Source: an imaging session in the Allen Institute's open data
# Fast motion turns down the PV cells of visual cortex, and contrast pulls them apart

Parvalbumin (PV) interneurons are usually described as the cortex's automatic brake: the stronger the input, the harder they inhibit. The 69 PV cells recorded here, in one column of a mouse's primary visual cortex, often did something else. A bold, fast-moving pattern pushed 59 of them below the level they held on a blank screen a moment earlier. A sixteenfold increase in contrast barely changed their average activity, because 29 cells rose while 27 fell. And movement on the wheel excited most of them, but those nearest the surface only briefly: a run in front of a grey screen strongly dimmed them.

The cells agreed closely about the speed and axis of visual motion, and disagreed about contrast and running. Their average therefore hides much of what they signal.

## The cells and the experiment

From other work, most PV cells are fast-spiking basket cells. They collect excitation from many nearby pyramidal neurons and from the thalamus, and they inhibit the cell bodies of those same pyramidal neurons. They are themselves inhibited by each other and by somatostatin (SST) interneurons. Their connections are dense but not indiscriminate: a PV cell most strongly inhibits the pyramidal cells that excite it strongly and share its visual preferences (Znamenskiy et al., 2024, Neuron).

The mouse was a 110-day-old male whose PV cells made the calcium indicator GCaMP6s. It sat head-fixed on a wheel for about an hour, with no task. Eight planes, each 400 µm across, were imaged 9.5 times a second. The top plane, at 50 µm, held fine processes. The other seven gave 69 usable cell bodies: 18 "upper" cells at 100–196 µm, in layer 2/3, and 51 "deeper" cells at 248–390 µm, probably reaching layer 4.

Broad stripes, called gratings, drifted across a screen in eight directions, for two seconds at a time with one second of grey between. In two blocks they drifted at one cycle per second (1 Hz) and their contrast varied from 5% to 80%. In two other blocks contrast stayed at 80% and the drift rate varied from 1 to 15 Hz, or 25 to 375 degrees per second. Stripe width never changed, so speed and flicker rate cannot be told apart. There were 1,094 gratings, 26 blank trials and a six-minute grey pause halfway through.

Responses below are changes in a cell's brightness, as a percentage of its usual brightness above the surrounding tissue. They follow firing slowly and are not spike rates.

## Fast gratings suppress most PV cells

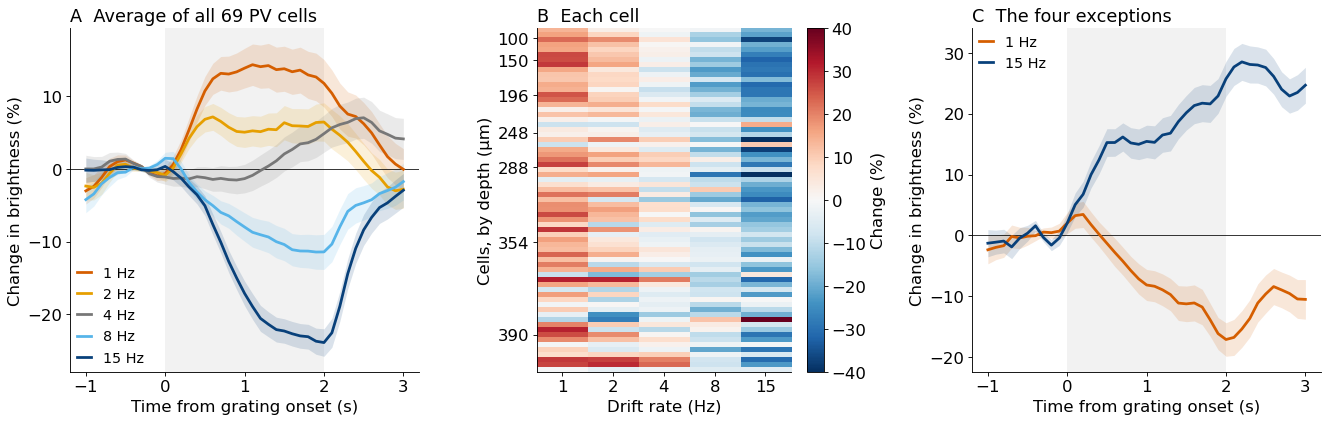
The average response fell steadily with drift rate (panel A; grey marks the grating and bands show standard errors). Relative to the moment before the grating, it was +13% at 1 Hz, +6% at 2 Hz, +1% at 4 Hz, −9% at 8 Hz and −18% at 15 Hz. At 8 Hz, 34 cells were significantly suppressed and none was excited. At 15 Hz, 59 were suppressed. The slowest grating was the best of the five for 62 of the 69 cells, although 1 and 2 Hz tied when the mouse was still.

Suppression reached every depth but was strongest near the surface (panel B), averaging −26% in upper cells and −15% in deeper ones. The upper cells' average fell on 93% of 15 Hz trials. Their responses to slow and fast gratings parted within 0.2–0.3 seconds, diverged for as long as the stripes stayed on, and largely rejoined within a second of their ending. The labelled processes at 50 µm dimmed too, so the effect was not confined to cell bodies.

A dip could be merely the fading of the previous response. But 15 Hz gratings also left the cells about 30% below the 11 blank trials mixed into the same blocks, and 16% below all 26 blanks. By the end of such a grating, the median cell had two-thirds of the brightness it held at rest during the long grey pause. Suppression persisted in 56 cells when the wheel was still. The excitation at 1 Hz is less secure: in these blocks it hardly exceeded the blanks, so part of it is probably recovery from earlier fast gratings.

These cells must therefore be quite active in front of a grey screen, and fast motion takes some of that activity away. That background varied, however. In the brief grey period that opened the session, with the mouse restless, the cells were dimmer than during the first gratings.

The likeliest mechanism is a loss of excitation. A grey screen is not silence for the visual pathway: it supports a rhythmic thalamic input to cortex, near 60 Hz, which contrast suppresses (Saleem et al., 2017, Neuron). Fast stripes might interrupt such background drive while moving too quickly to recruit many local pyramidal cells in its place. Active inhibition from SST cells is an alternative. Both are guesses, since neither input was recorded. Less PV activity also need not mean that pyramidal cells are released. Mouse visual cortex behaves as an inhibition-stabilised network (Sanzeni et al., 2020, eLife), in which excitation and inhibition can fall together.

## Four cells do the opposite

Four cells, at 248–390 µm, preferred 15 Hz to 1 Hz, and did so in both blocks (panel C above). Slow gratings lowered them by 8–12%. The fastest raised them by 4–44%, significantly in three of the four. A drop in brightness caused by the microscope or by blood flow would hardly spare these cells while dimming their neighbours.

As expected of cells that a strong, slow grating suppresses, all four responded less as its contrast rose. They also shared two traits that played no part in singling them out. All four brightened by 46–53% when the mouse fidgeted, twice as much as the median cell, though ten other cells did as much. Their trial-to-trial fluctuations correlated at 0.34 with each other, but at only 0.16 with the remaining cells, which correlated at 0.33 among themselves.

They may be a small, separately driven group. One candidate is the chandelier cell, which sometimes expresses PV, is excited by locomotion and can be suppressed by visual stimuli (Seignette et al., 2024, eLife). But the best-studied chandelier cells lie nearer the surface, and four cells cannot define a type. They could equally be basket cells that the main PV population normally holds down, and that escape when it goes quiet.

## Contrast changes which cells are active more than how much

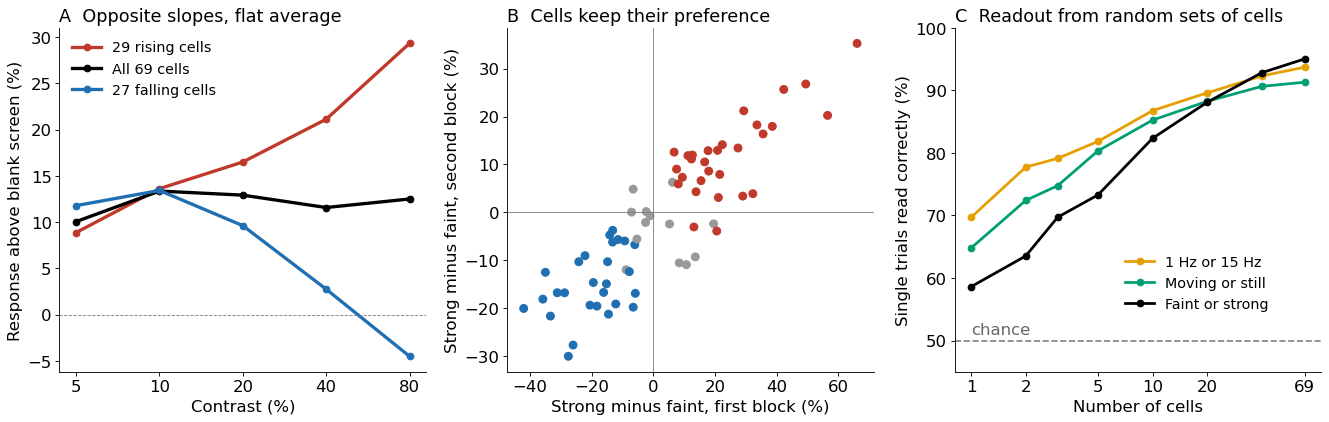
Averaged over all cells, responses to slow gratings of 5, 10, 20, 40 and 80% contrast were 10, 13, 13, 12 and 12% above blank trials (panel A). The height of this line rests on only 15 blanks; measured from the moment before each grating, it was 3–9%. Its flatness is better measured: the strongest grating exceeded the two faintest by 0.7 points, with a standard error of 1.9.

Individual cells were far from flat. In 29 "rising" cells the response grew from 9% at the lowest contrast to 29% at the highest. In 27 "falling" cells it peaked at 13% for a grating of only 10% contrast, then sank to about −4%. Faint gratings recruited both sets about equally, and strong ones separated them. Shuffling the contrast labels typically produced no such cells, and never more than four.

Most cells kept their preference. Across two blocks that began 34 minutes apart, preferences correlated at 0.87 (panel B). They remained when the mouse was still, although falling cells then outnumbered rising ones 28 to 13. They formed a continuum, with no sign of two separate classes. Rising and falling cells were intermingled: neighbours were no more alike than distant cells, and the trend with depth was not significant.

The balance was not exact. Between 0.2 and 0.6 seconds after onset, strong gratings did drive the population harder than faint ones, by 6 points. In the second after the grating ended, they left it 11 points lower. Strong gratings also won when they moved horizontally, by about 11 points, and in the first block when the mouse was moving. The flat line describes the sustained response, over all directions, of a mostly resting animal.

Other work offers a plausible source for the two slopes. Many layer 2/3 pyramidal cells prefer low contrast, while SST cells respond mainly at high contrast (Millman et al., 2020, eLife). Falling PV cells could draw their excitation from those pyramidal cells, or receive more SST inhibition. Rising cells could be tied more closely to thalamic input. The early advantage and later deficit for strong gratings would fit quick excitation followed by slower suppression. If PV cells inhibit the partners that excite them, rising contrast would shift inhibition from one pyramidal subnetwork to another. That consequence is untested here.

## Most PV cells favour horizontal motion

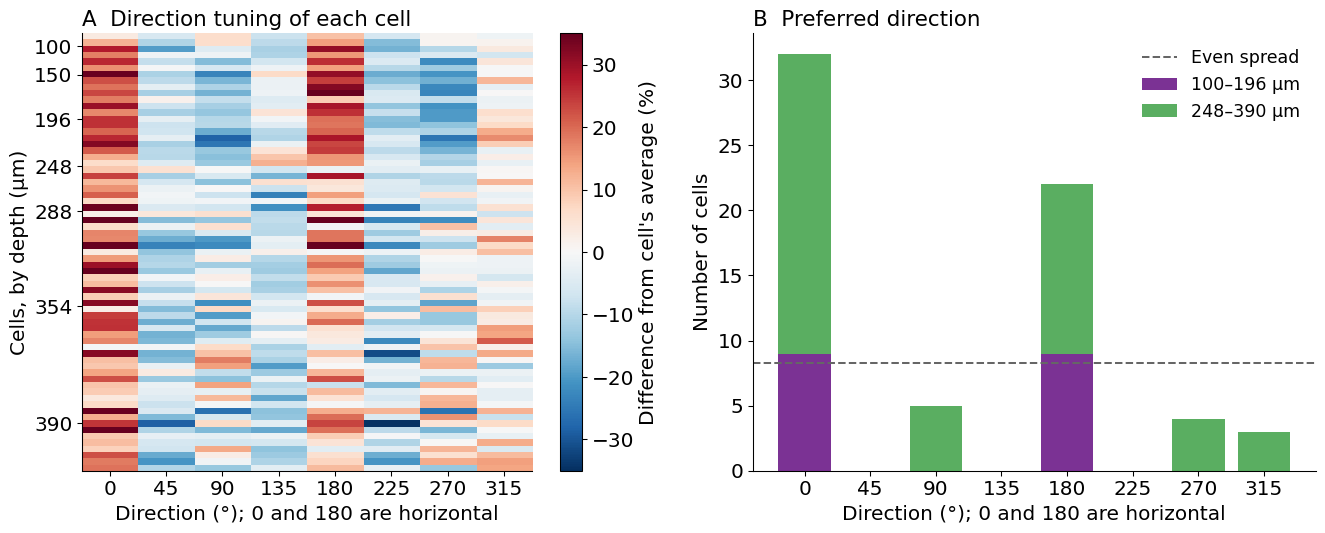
For strong gratings at 1–4 Hz, 66 of the 69 cells responded differently to different directions, and they mostly made the same choice. Fifty-four of the 66 preferred one of the two horizontal directions, meaning vertical stripes sliding sideways, where an even spread would give 16 or 17. All 18 upper cells did so, splitting nine and nine between the two directions. The 12 tuned cells with other preferences all lay at 248 µm or deeper.

Horizontal motion raised the population 22 points above the other six directions, which on average evoked almost nothing (+2%). The bias appeared in all four blocks and was just as large when the mouse was still. It faded with speed, from about 24 points at 1–2 Hz to 4 points at 15 Hz, where suppression took over.

Light from surrounding processes can make cells look alike, and it may inflate this effect. Yet even with deliberately too much of that background removed, 45 of 59 tuned cells preferred horizontal motion.

A cell that pools many differently tuned neighbours averages away their individual preferences and keeps whatever bias they share. That could explain this result, and horizontal flow is what a walking mouse sees to its side. Other interneurons and layer 2/3 pyramidal cells are known to favour front-to-back motion, but only at low contrast (Millman et al., 2020). The bias here differs, covering both directions and peaking at the highest contrast. It could belong to this part of the visual field, or partly reflect the eyes following the stripes, since eye movements were not examined.

## Movement lifts deeper cells, but upper cells only briefly

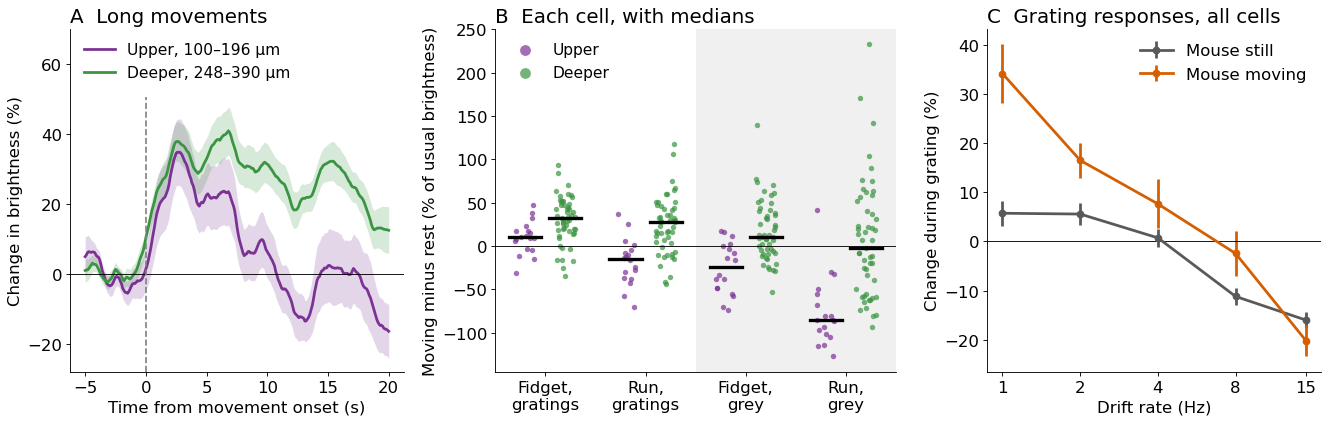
The mouse mostly rested. It spent about 12 minutes fidgeting, rocking the wheel at around 2 cm/s, and only 93 seconds running fast, at around 35 cm/s.

Fidgeting excited 55 cells and suppressed seven. The median change was +23%, as large as the effect of the visual stimuli, and each cell's change was consistent between the halves of the session (correlation 0.89). Over 26 onsets of long movements, upper and deeper cells rose together by about 35% within three seconds (panel A). Then they parted. Between 10 and 20 seconds, with the wheel still mostly turning, upper cells were back at baseline while deeper cells remained 24% above it. After brief movements no such gap remained.

Running divided the population, exciting 24 cells and suppressing 23. Seventeen of the 18 upper cells fell below their resting level, 12 of them significantly. Cells responded to fidgeting and running in a similar order (correlation 0.7), and the screen mattered as well as the pace (panel B). During gratings, fidgeting raised the median upper cell by 10% and running lowered it by 15%, while both raised deeper cells by about 30%. In the grey pause, even fidgeting lowered upper cells, by 25%. Running there cut them to a third of an unusually bright resting level and left the median deeper cell unchanged.

The running result rests mainly on two bouts, of 45 and 27 seconds, one during gratings and one during grey. Despite their different effects overall, they ranked the cells alike (correlation 0.86). Upper cells dimmed whether they were slowly drifting into focus or out of it, which argues against a simple shift of the brain. But the tissue between cells dimmed in every plane during long movements, so blood absorbing light (Yogesh et al., 2025, eLife) may contribute.

The depth pattern resembles a much larger study in which, on a grey screen, PV cells above 300 µm tended to correlate negatively with running speed and deeper ones positively (Dipoppa et al., 2018, Neuron). This session adds a time course. A reasonable guess is that the arousal accompanying a movement first excites nearly all PV cells, and that a slower inhibition then overtakes the upper ones.

## Movement amplifies the response to slow gratings

Movement also changed what the cells did with a stimulus (panel C above). In the drift-rate blocks, a strong 1 Hz grating raised the population by 6% when the mouse was still and by 34% when it was moving. A 15 Hz grating lowered it by 16% and about 20% respectively, starting from a higher level in the moving animal. The gap between slow and fast gratings thus more than doubled. It widened in 62 of the 69 cells and in both blocks, far more than when the movement record was shifted in time (p ≈ 0.002). The mouse was not detectably more inclined to move for any particular grating.

A constant extra drive would lift all responses equally. Movement instead seems to amplify visual excitation where there is some, probably by raising the gain of the pyramidal cells that feed PV cells. In keeping with this, during the 56 seconds of fidgeting in the grey pause only 36 cells rose. The amplification varied, though. In the contrast blocks, movement raised the response to the same strong grating only from about 2% to 16%, and favoured strong over faint gratings in the first block but not the second.

## Ten to twenty cells report the stimulus and the behaviour

Much of the cells' variability was shared. With the mouse still and the same grating repeated, the average pair fluctuated together with a correlation of 0.31, reaching 0.59 among the brighter, less noisy upper cells. One common signal, probably including some background light, accounted for 35% of the variability. Even rising and falling cells moved together, which suggests that they ride on the same background activity despite their opposite tuning.

Information about contrast lay largely in the differences between cells. A weighted sum of their responses, allowing for each cell's starting level and tested on trials it had not seen, told faint gratings (5–10% contrast) from strong ones (80%) on 59% of trials with one randomly chosen cell. It reached 82% with ten cells, 88% with twenty and 95% with all 69 (panel C of the contrast figure). The plain average of those same 69 responses did no better than chance. Weights learned in one half of the session still scored 92% in the other.

Ten cells told 1 Hz from 15 Hz on 87% of trials, and moving from still on 85%; here even the plain average scored about 75–80%. Direction needed more. Among eight choices, where chance is 12.5%, ten cells scored 35% and all 69 scored 70%, against 17% for their average. Beneath the common horizontal bias, cells therefore keep some tuning of their own. Subtracting one cell from another cancels their shared fluctuation and exposes these differences. Whether any neuron in the brain reads them this way is unknown.

## How far this goes

This is one hour in one mouse, and it says nothing about learning. The focus apparently drifted, so that 26 cells changed in baseline brightness more than twofold. Upper cells changed most, typically about sixfold, so comparisons of response size across depth are rough. The order of stimuli was random, so drift cannot create the tuning. Among the 43 steadier cells, 35 preferred slow to fast gratings, 22 rose with contrast and 14 fell, which gave their average a mild upward slope. The near-perfect cancellation may thus depend on which cells were sampled, while the opposing slopes do not.

What the session shows is that a stronger or faster stimulus does not simply recruit more PV activity. In this column, the speed and axis of motion and the animal's own movements set the overall level, while contrast mainly decided which PV cells supplied it.

